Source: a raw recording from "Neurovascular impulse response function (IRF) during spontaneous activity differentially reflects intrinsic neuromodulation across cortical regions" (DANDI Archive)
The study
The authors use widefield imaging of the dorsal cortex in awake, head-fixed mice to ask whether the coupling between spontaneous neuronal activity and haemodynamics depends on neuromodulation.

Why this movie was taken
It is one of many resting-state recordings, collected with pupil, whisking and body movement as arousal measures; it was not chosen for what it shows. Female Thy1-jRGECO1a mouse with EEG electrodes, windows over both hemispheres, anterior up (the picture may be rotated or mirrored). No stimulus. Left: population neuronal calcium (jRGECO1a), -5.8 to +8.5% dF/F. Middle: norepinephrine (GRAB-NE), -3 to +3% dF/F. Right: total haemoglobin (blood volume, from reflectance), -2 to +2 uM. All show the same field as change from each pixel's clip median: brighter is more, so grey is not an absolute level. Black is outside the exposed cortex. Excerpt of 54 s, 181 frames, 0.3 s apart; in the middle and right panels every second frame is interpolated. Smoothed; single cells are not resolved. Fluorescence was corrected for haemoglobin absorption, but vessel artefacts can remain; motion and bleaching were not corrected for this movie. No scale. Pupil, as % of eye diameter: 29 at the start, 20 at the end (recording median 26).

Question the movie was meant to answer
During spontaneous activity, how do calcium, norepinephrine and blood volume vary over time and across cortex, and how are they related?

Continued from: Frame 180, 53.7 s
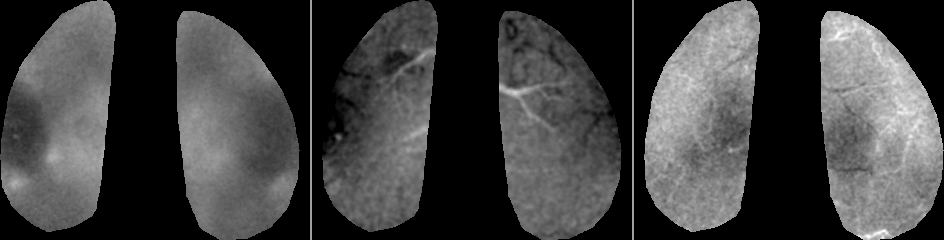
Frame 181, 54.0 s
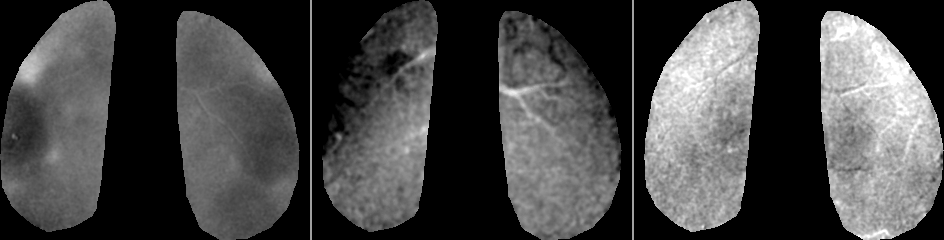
Anterolateral cortex fires again as the clip ends, strongly at the edge of one hemisphere and only weakly opposite, while medial activity fades and lateral cortex stays deeply silent on both sides. Neighbouring networks are therefore still alternating, with unequal coupling across the midline.

Blood volume rises further, most in anterior and anterolateral cortex, and the drained medial core refills to just above its median. The new firing is too recent to explain this, but anterolateral and medial activity around 53.1–53.4 s came up to a second earlier, as neurally driven dilation requires. Medial filling may also reflect a shared vascular drive or fading constriction. Bright and dark edges now flank an anterior vessel, so movement contributes.

Apparent norepinephrine falls further anterolaterally, mainly in one hemisphere, but rises clearly over medial and posterior cortex, although blood volume rises there too. Uniform absorption cannot produce that split, but absorption effects can differ between regions, and the darkest GRAB-NE lies where filling is greatest, so neither change is secure as release. Across the clip, blood volume combines lagged local responses with broad swings that usually oppose apparent norepinephrine, most consistently in anterior and lateral cortex; cause remains unresolved.

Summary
Pyramidal neurons normally recruit arteriolar dilation about a second after firing, while locus coeruleus norepinephrine can constrict vessels and alter firing. In this quiet, small-pupil animal, pyramidal populations fired in sub-second, mostly paired patches, most strongly in lateral cortex (19.8, 40.5, 49.8 s), with one strong medial burst in both hemispheres (28.2 s). Some sequences moved backward (37.2–37.8, 41.7–42.6 s). Callosal or shared thalamic drive probably paired the hemispheres, though not always equally (42.9, 46.8 s).

Blood volume swung broadly over about a second or a few. It started high medially, collapsed at 13.8, 18.0 and 22.2 s, peaked medially at 28.8 s after medial firing, emptied at 40.2 and 42.6 s, stayed low medially to about 48 s, and was high again at 54.0 s. Some refills followed bursts by about a second (34.2, 50.4 s).

Apparent norepinephrine usually moved opposite to blood volume: raised at 13.8, 36.0 and 42.6 s, lowest at 34.8, 51.0 and 53.4 s. It did not track the pupil, which shrank steadily and then stayed small.

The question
The movie answers this partly. Calcium is fast and regional, whereas blood volume and apparent norepinephrine are broader. After the shared signal is removed, local blood volume follows local calcium by about 0.9 s, weakly but consistently (r about 0.27 in this run and in another of the same mouse), and visibly at 49.2–50.7 s. Blood volume also filled over silent cortex (38.4, 54.0 s) and fell before a large burst (40.2 s), so local firing alone does not explain it. Apparent norepinephrine and blood volume are opposed over the whole cortex (r about -0.5), strongly in anterior and lateral cortex (-0.7 to -0.8) but hardly in posterior cortex of one hemisphere (-0.1), with neither leading clearly at 0.6 s sampling. Exceptions include 8.4 and 28.8 s. Calcium had no strong relation to norepinephrine.

Release cannot be separated from artefact here. In a recording from the dataset made in another mouse with a GRAB sensor that does not bind norepinephrine, the signal fluctuates about as much (SD near 0.6%) and also opposes blood volume laterally while following it medially, although its cortex-wide opposition is weaker (-0.2). Elsewhere, an inert fluorophore showed haemodynamic signals as large as GRAB responses, varying between regions (PMC12119086). Movement, single samples every 0.6 s, which can alias pulse or breathing, and few slow cycles also prevent a causal conclusion or proof that norepinephrine changes coupling.

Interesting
1. Lateral and anterolateral cortex sometimes trade deep suppression and firing on both sides (6.0, 49.8, 52.2–53.1 s), but they also fire together (18.6, 40.5, 51.6 s), and over the clip their activity is slightly positively correlated (r 0.1–0.2). So alternation is an occasional pattern, perhaps travelling waves crossing neighbouring areas, rather than a rule. Phase maps at higher frame rate over whole recordings, then silencing one area or the callosum, would test it.

2. Medial cortex stayed drained for about 5 s after 42.6 s while its rim refilled, yet medial vessels filled strongly at 27.6–29 s around a medial burst. Its arterioles may be more sensitive to norepinephrine, or medial filling may depend on strong medial firing. I am moderately sure of the pattern. Two-photon arteriole imaging with local adrenergic blockade would separate these.

3. Vessels converging on the midline, possibly veins, were dark in GRAB-NE until about 17 s, flipped repeatedly, and stayed bright from about 35 s. The same vessels appeared in calcium, and vessels in the norepinephrine-insensitive recording also flip between bright and dark, so norepinephrine release is very unlikely. Slow oxygenation change, uneven bleaching or movement could explain this; oxy- and deoxyhaemoglobin maps and motion correction would test it.

